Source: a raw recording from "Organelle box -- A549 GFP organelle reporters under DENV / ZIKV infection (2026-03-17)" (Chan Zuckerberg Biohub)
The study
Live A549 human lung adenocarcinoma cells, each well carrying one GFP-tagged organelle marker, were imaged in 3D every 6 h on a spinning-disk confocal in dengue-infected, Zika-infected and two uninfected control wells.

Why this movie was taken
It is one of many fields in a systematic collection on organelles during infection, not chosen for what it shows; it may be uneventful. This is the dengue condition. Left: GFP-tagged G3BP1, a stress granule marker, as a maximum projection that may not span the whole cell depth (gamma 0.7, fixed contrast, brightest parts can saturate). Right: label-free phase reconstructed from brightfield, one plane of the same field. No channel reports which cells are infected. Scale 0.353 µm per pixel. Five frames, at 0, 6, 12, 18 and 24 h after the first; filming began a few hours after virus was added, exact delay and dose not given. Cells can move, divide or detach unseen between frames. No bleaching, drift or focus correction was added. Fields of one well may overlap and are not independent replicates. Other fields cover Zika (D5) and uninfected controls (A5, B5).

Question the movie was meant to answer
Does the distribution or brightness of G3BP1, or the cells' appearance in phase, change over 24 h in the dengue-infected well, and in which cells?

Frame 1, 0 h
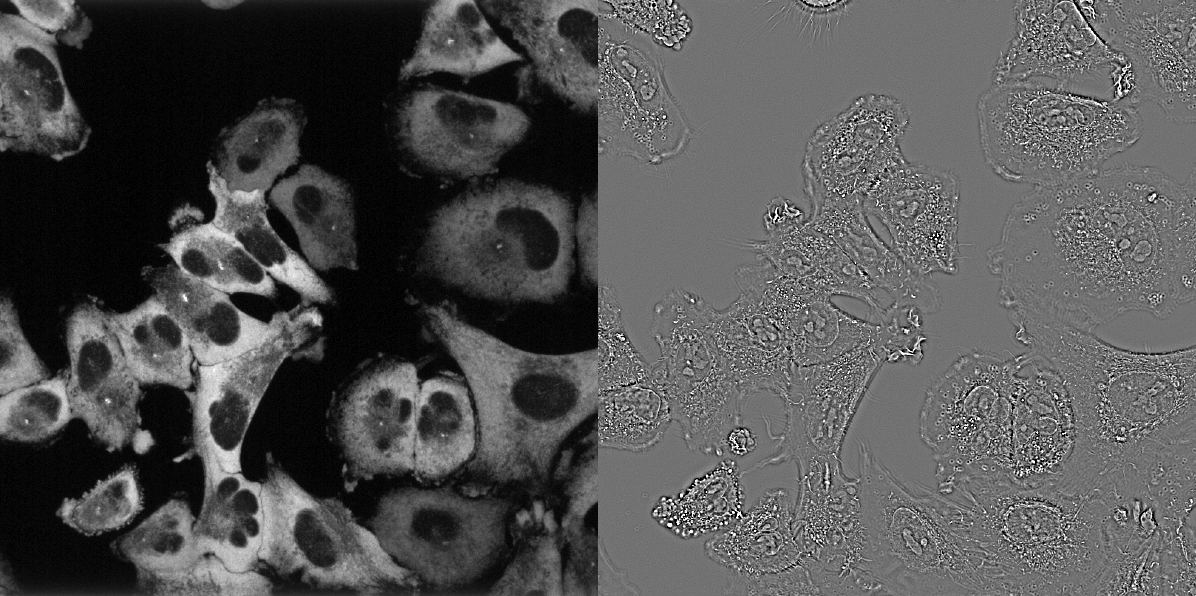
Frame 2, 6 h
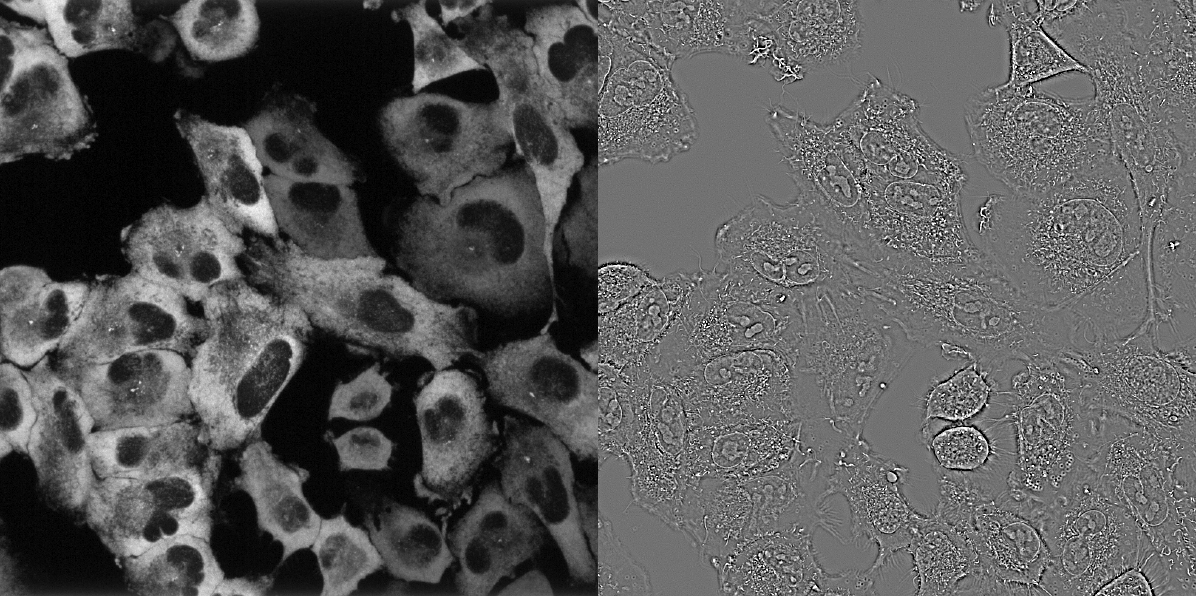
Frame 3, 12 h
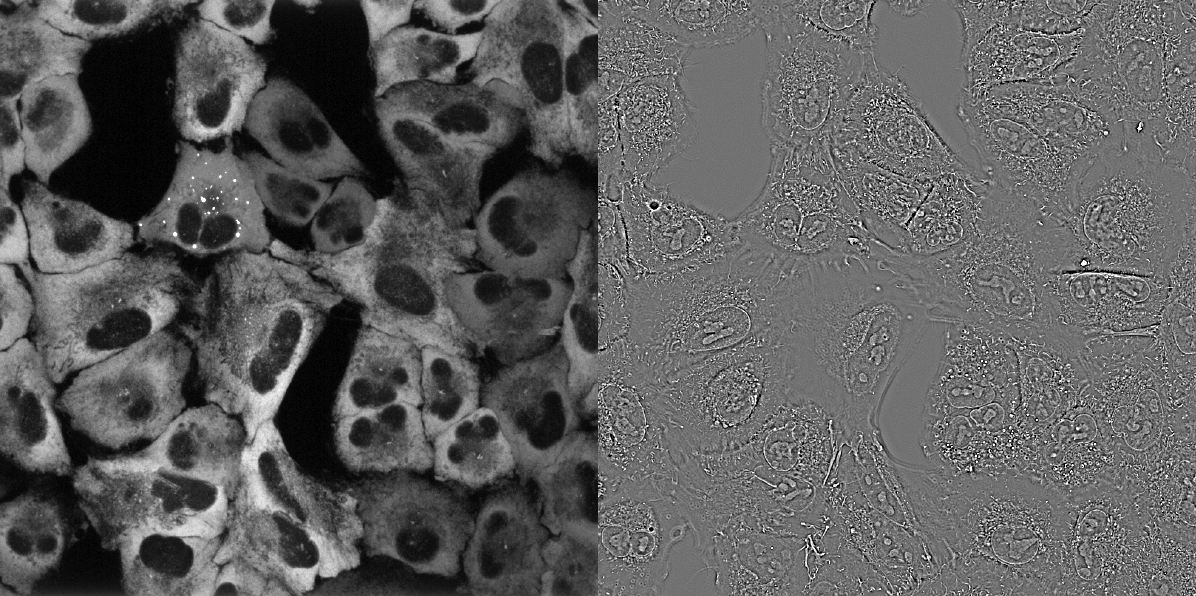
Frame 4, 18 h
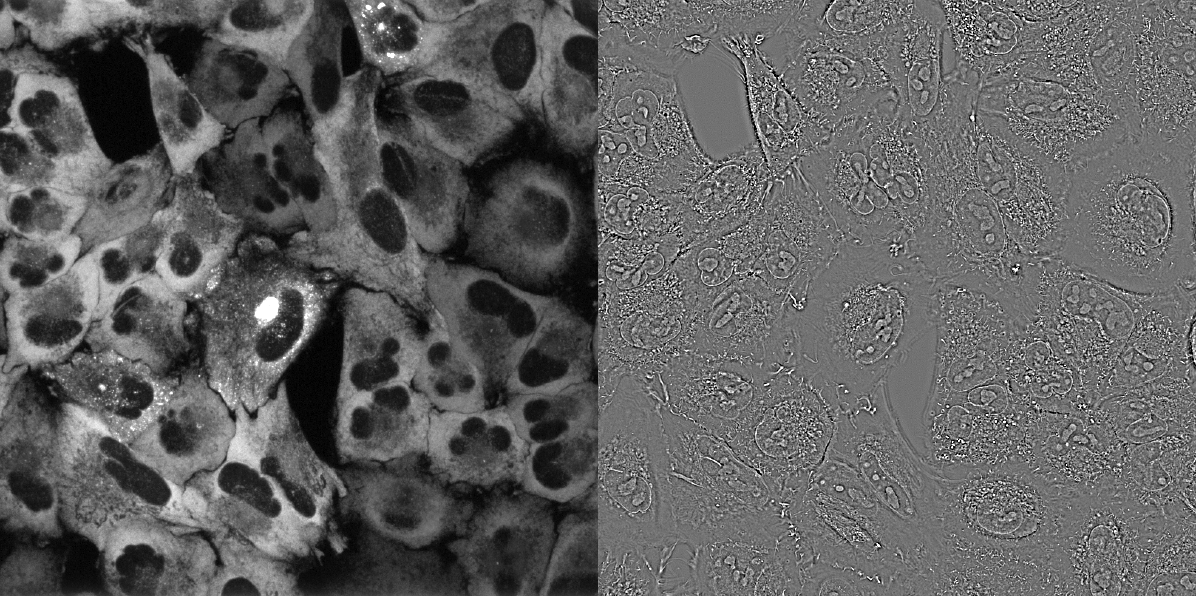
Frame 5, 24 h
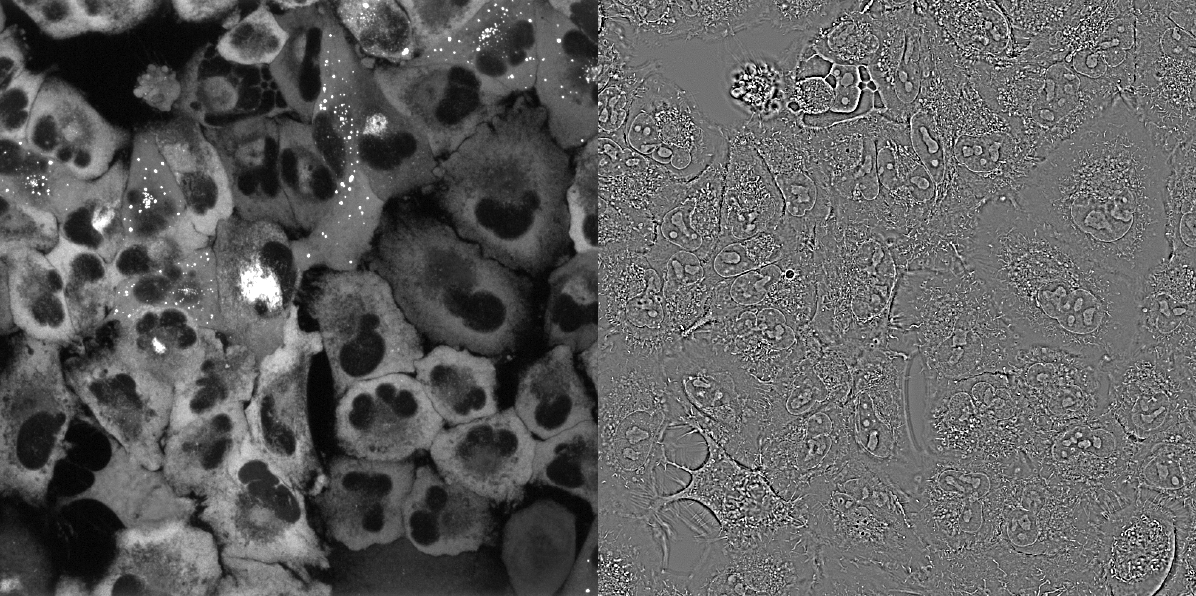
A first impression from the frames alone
One cell gathers G3BP1 into a single giant juxtanuclear mass that enlarges and roughens instead of forming scattered granules. Seen: no mass at 12 h; a compact, smooth-edged, saturated body about 10 by 7 µm at 18 h; a ragged, mottled body about 15 µm at 24 h in what is probably the same cell. Smaller juxtanuclear masses appear in three other cells at 24 h. Established: ordinary stress granules are usually many, small and dispersed, while aggresomes and flavivirus replication membranes are juxtanuclear. Inference: this may be an inclusion, G3BP1 held at replication membranes, or coalesced condensates. The loss of a smooth outline argues against a simple relaxed liquid drop, although saturation and projection hide internal structure. The notes report no such mass in the three control fields, and recurrence in a second dengue field.

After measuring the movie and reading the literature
Stress-granule protein piles up beside nuclei in dengue
In three fields of one dengue-infected well, about nine cells gathered a stress-granule protein into a bright mass beside the nucleus, and none was seen in two uninfected fields, but only one of three masses present at 18 hours clearly grew and its cause was not tested.

What could not be tested comes first: no label shows infection, viral RNA or membranes, so the cause of the mass is inferred.

The mass itself is real. In a cell with a long, indented nucleus there is nothing in the nuclear bay at 12 h, a compact G3BP1 body at 18 h and a larger ragged one at 24 h. At one grey threshold it goes from 52 to 105 um2 and its solidity falls from 0.94 to 0.69. Much of it is clipped (81%, then 69% of bright pixels), so its inner structure at 18 h and the true gain in signal are unknown. A maximum projection could also merge granules at several depths. Phase shows no dead cell on top.

The first reading is wrong on two points. This cell also has many fine puncta at 18 h, and it is not alone. By strict test plus viewing, about nine cells in three dengue fields carry a compact mass at 18 or 24 h: three in this field, up to four in DENV_7 and two in DENV_4. None was seen in two uninfected fields. The strict test is not decisive alone: it also fired 12 times on bright cytoplasm in dengue fields before 18 h, and its fixed threshold is harder on dim controls. The Zika field has granules and tight clusters. All dengue fields share one well.

Nor is enlargement the rule. Of three masses confirmed at 18 h, one grew, one appears broken up at 24 h and one is not found.

The best explanation, about even odds, is G3BP1 gathered at or beside the perinuclear membranes where flaviviruses replicate. Those compartments measure 50-300 um2 and occur with dengue, though most masses here are smaller. G3BP1 colocalizes with dsRNA and NS5 in Zika-infected Huh7 cells. Against it, G3BP1 granules in West Nile and Zika infection lay next to dsRNA structures, not in them. The main rival is clustering of stress granules or RNase L-dependent bodies: one DENV_7 cell, probably the same in both frames, goes from granules with a small cluster to a single mass, and masses can come apart. An aggresome is less likely.

The record reports no result and has no paper. Nearest in print is G3BP1 at Zika replication sites (PMC6613768). What remains is the live appearance, and sometimes loss, of large juxtanuclear masses in dengue-infected A549. That is a new case of a known kind. Unclipped z-stacks with dsRNA, NS3 and ER stains, in cells lacking RNase L or PKR, would decide.

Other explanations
Stress granules or RNase L-dependent bodies clustered near the nucleus, about 32%. For: fine puncta accompany the mass at 18 h; one probable DENV_7 cell has granules plus a small cluster at 18 h and a mass with almost no granules at 24 h; a Zika cluster at 18 h is looser at 24 h; a DENV_7 mass breaks up. Against: both DENV_4 masses sit in cells without visible scattered granules, though frames are 6 h apart.
Aggresome or inclusion of GFP-G3BP1, about 12%. For: juxtanuclear, ragged. Against: none seen in two uninfected fields with the same reporter; loss or break-up of two masses in 6 h. No p62, vimentin or ubiquitin data.
Debris or overlying cell, about 3%. Against: phase and recurrence.
Display or projection, about 3%. Clipping and maximum projection can make a cluster of granules at several depths look like one solid body, and hide its structure; they cannot create the strong local signal, and controls were processed alike. A single continuous body is therefore not proven.

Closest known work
Nearest: PMC6613768 (passages opened). G3BP1 colocalizes with dsRNA, NS5 and E in Zika-infected Huh7 cells. Differs: Zika, Huh7, fixed cells. Left as new: the live appearance of large juxtanuclear G3BP1 masses in dengue-infected A549, over hours.
PMC10754076 (passages opened): live imaging of perinuclear replication compartments, Zika and dengue. Similar place, size and time; no G3BP in the passages returned.
PMC10830107 (passages opened) and review PMC11234502 (passages opened): A549 work on G3BP1, stress granules and RLBs; West Nile and Zika granules adjacent to dsRNA; review says RLBs hold sfRNA in dengue, Zika and West Nile. No single giant mass in the passages.
PMC4081823 (passages opened): G3BP1 colocalizes with DENV-2 RNA in cytoplasmic puncta, Huh7, fixed.
PMC13336449 (passages opened): G3BP1 associates with sfRNA; methods mention a juxtanuclear sfRNA signal at replication organelles.
PMC8857493 (passages opened): discussion places stress-granule signal at vesicle packets; dengue and Japanese encephalitis virus are said to promote granules only with a VCP inhibitor, unlike the granules seen here. 
PMC8177694 (passages opened): dengue RNA escapes RNase L decay; no G3BP1 passage.
PMC12282152 (abstract only): an arterivirus recruits G3BP1 to replication sites.

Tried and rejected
Local-contrast counts were rejected: they fired on bright cell edges in every field, controls included.
Strict count (opening removes objects under about 2 um, linear intensity >0.8, >=5 um2), at 0/6/12/18/24 h: DENV_2 1,2,2,2,3; DENV_7 0,2,3,3,2; DENV_4 1,0,1,0,2; Zika 0,0,2,4,4; both uninfected fields 0 throughout. This does not by itself show late onset: dengue fields gave 12 hits in 9 frames before 18 h, which I read as bright cytoplasm (6 and 12 h frames viewed in all three; 0 h frames of DENV_4 and DENV_7 not viewed), and 12 hits in 6 frames later, of which about 10 are masses by eye. The absolute threshold also favours brighter fields, and uninfected2_8 is dimmer at 24 h (99th percentile 0.45 against 0.57-0.65 in dengue; uninfected1_5 0.61), so the control zeros rest on viewing as well. Viewing was not blind. Total cells were not counted, so no per-cell rate is given. Dengue against Zika was not tested. DENV_0, ZIKV_8 and two controls were not opened (limit of five).

